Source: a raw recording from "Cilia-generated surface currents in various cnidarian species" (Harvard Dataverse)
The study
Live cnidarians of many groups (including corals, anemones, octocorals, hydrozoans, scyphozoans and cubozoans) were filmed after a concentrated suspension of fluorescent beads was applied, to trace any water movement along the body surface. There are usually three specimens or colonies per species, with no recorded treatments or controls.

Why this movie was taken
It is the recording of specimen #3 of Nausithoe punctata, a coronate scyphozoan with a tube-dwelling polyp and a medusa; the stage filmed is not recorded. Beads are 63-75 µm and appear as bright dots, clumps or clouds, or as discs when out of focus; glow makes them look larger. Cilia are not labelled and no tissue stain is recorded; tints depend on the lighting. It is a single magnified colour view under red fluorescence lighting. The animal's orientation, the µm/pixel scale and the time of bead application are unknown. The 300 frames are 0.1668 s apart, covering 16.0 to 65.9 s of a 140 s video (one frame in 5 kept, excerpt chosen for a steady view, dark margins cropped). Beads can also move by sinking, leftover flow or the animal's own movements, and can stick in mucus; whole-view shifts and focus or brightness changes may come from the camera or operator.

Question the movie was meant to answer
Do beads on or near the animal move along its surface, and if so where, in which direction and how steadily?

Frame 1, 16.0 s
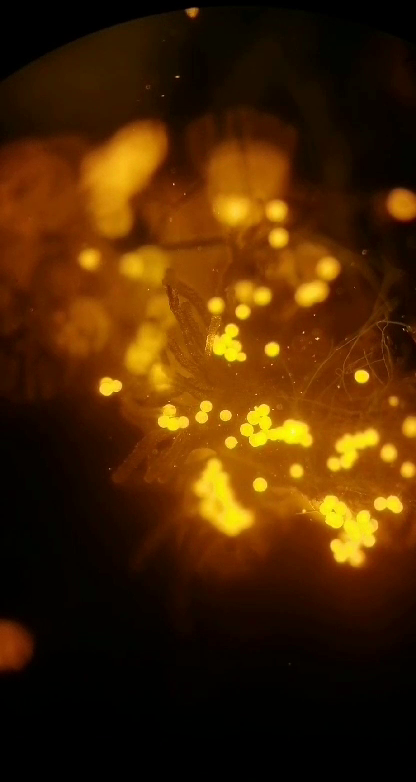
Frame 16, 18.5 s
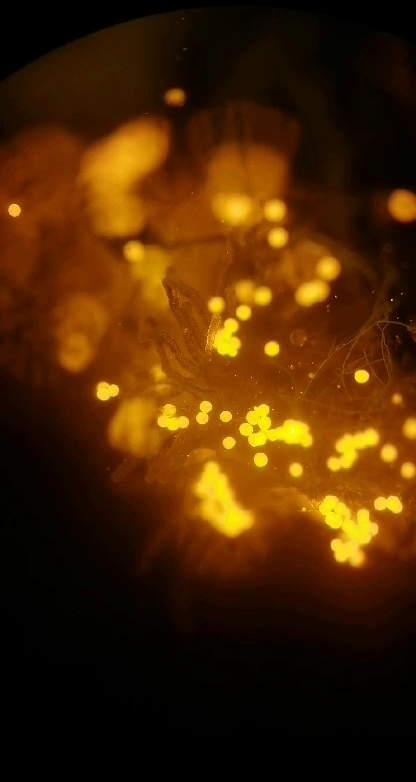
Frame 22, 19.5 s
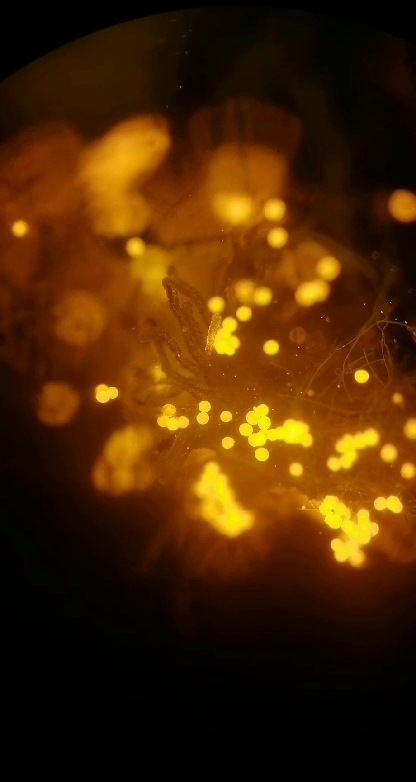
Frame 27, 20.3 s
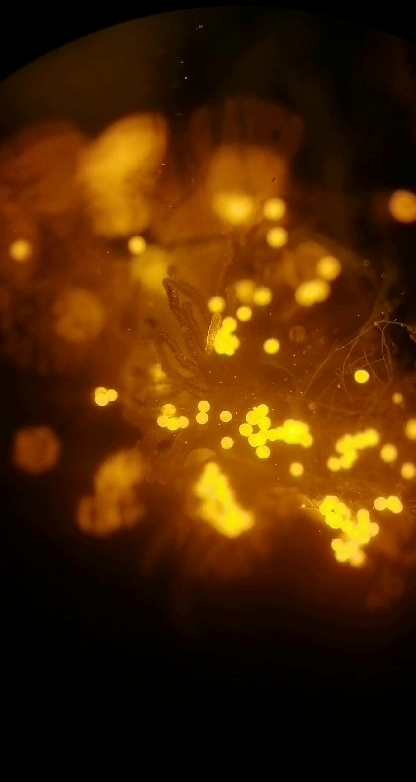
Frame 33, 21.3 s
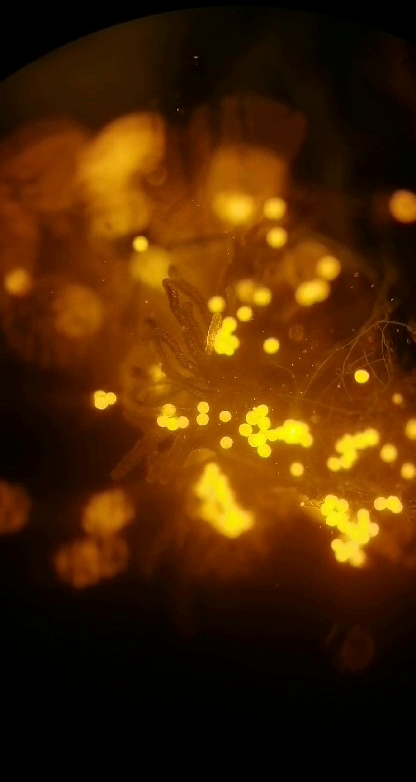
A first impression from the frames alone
Persistent two-sided convergence on one line beside the crown, which delivers large beads and then stalls them. Seen: specks move toward the row from both sides throughout the 50 s, slowing near it. One large bead from the lower side reaches the row by about 22 s and stops. A second moves in from between the lower clumps after about 50 s and stops near the row. Sinking or one-way leftover flow cannot bring opposite streams to one line. Inference: the line could be where two ciliary fields meet, an inflow zone near the mouth, the foot of a convection plume, or the point where flow turns into depth. It is the most stable flow feature here, lasting while outside particles change direction. Water converging in the image plane must leave in depth, so the line predicts an upward or downward outflow that has not been looked for. The driver and the mouth position are unknown.

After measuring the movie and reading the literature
Specks close on the polyp from both sides
In film of a tube-dwelling jellyfish polyp, most drifting specks near its body move in from both sides toward one line along it, and a second polyp shows the same, but nothing filmed tells whether the animal's cilia or water circulating for other reasons drives it.

What drives the flow is untested: there is no dead polyp, empty tube, dimmed lamp or depth-resolved recording. What can be checked is the motion.

The view shows a polyp with tentacles at left and a column or tube running right (stage inferred from anatomy). Large beads lie in a row over its axis. The first reader's main observation is right: 122 of 134 upper and 48 of 53 lower tracks head toward the row, and nearly all in-focus ones do. Kymographs show the two streams directly. Transverse velocity reverses at y 407-423 on the left and 435-450 on the right, though one of these estimates is loose; farther right there is no clean line. Three of three large beads tracked near the row approach it, one from above; one stops where it meets stuck beads.

Two parts of the description need narrowing. The line stays put for these 50 s, but convergence falls from about 0.15 to 0.09 per second. Zone speeds fall toward the line, yet only 57 of 107 upper and 17 of 39 lower tracks slow within themselves.

The predicted flow into depth has one-sided support: 69 upper tracks dim and blur on arrival, 16 that end short do not, and 32 lower tracks show no significant change. One speck clearly crosses the line, so layers at other depths exist. Projection could therefore contribute, but in-focus tracks alone still converge.

Specimen 2 shows a converging line too, slanted, and specimen 1 only sparse inflow (20 of 21 and 9 of 10 far tracks) with outward motion at the left. So opposed inflow is seen in three of three specimens and a line in two.

The published study of this dataset reports currents from foot to tentacles and mouth in Nausithoe polyps (PMC13111671). Here motion along the row is nearly zero. Speed is highest far from the animal, also among in-focus tracks (26 falling to 5 px/s), and the upper flow weakens with time. These favour, at about 50%, a bulk circulation closing over the body: warm plume, density flow of the salinity-adjusted suspension, or leftover motion (inference). Against it, the line follows the animal, a plume should not fade, and blurred lower tracks speed up. Ciliary inflow stays a strong rival at about 33%.

What remains new is the geometry, across the body rather than along it, in two of three specimens; I could not view the paper's figures or supplements. A dead polyp or empty tube under the same lamp would decide the cause.

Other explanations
1. Ciliary inflow by the polyp, flank currents converging in projection: about 33%. For: the source paper reports foot-to-tentacle-and-mouth currents in Nausithoe polyps; line locked to the animal and seen in 2 of 3 specimens; 42 of 49 left tracks in specimen 1 go outward past the tentacles, partly tentacle motion. Against: no along-row stream, no carriage on to a mouth seen, flow fastest far away, weakening.
2. Two layers merely overlapping in projection: about 12%. For: a fast speck crosses the line, upper specks blur there, only upper ones do. Against: in-focus tracks alone converge from both sides (99% and 100%) and three large beads approach from opposite sides.
3. Sinking alone: about 3%. For: beads are denser than seawater. Against: opposite in-plane directions; on an upright stereomicroscope sinking runs along the view (inference).
4. Tracking, drift or saturation artefact: about 2%. Against: steady view, background unsaturated at the line (R about 156), visible in kymographs.

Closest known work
Nearest opened: PMC13111671, same recordings; foot-to-mouth currents in Nausithoe polyps. Same: water drawn toward the polyp. Left as new: motion across the row with almost none along it, a line over the body, far-fast/near-slow speeds and weakening with time.
PMC13319206 (opened in part): black coral cilia carry particles to mouths and form counter-rotating vortices between neighbouring polyps. Differs: other animals, identified cilia, no converging line over one polyp in the passages read.
PMC7200650 (abstract only): Porites ciliary vortices compared with arrested cilia, the control missing here.
PMC11867613 (abstract only): simulated feeding and respiration flow of a fossil tube-dwelling polyp by contraction.

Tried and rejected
Template tracking lost bead 2 and the upper bead by locking on static neighbours; centroid tracking was used instead, and near clumps it hops to the clump. A single convergence point for the whole main movie was not meaningful (lower-left outlier), nor in specimen 1, where tentacle motion makes false tracks. The first focus measurement used a running-median background that could erase slow specks; repeated in green with another background and a control group, the upper result held and the lower stayed null. Per-track deceleration was tested and is not general (57 of 107, 17 of 39). Focus-restricted speeds were tested to see whether height alone made the far-fast/near-slow pattern and the fading; both survive for sharp upper tracks. Brightest glow cannot separate lamp from animal. Searches for lamp-heating artefacts and coronate polyp feeding flow found no direct match. Could the processing have made it? Projection could overlay layers (rival 2). The 31-frame median can drop stalled specks and shorten tracks near the line. The excerpt is 50 of 140 s, so persistence beyond it is unknown. Pooling thirds or tracks does not create the opposed directions, which kymographs show.

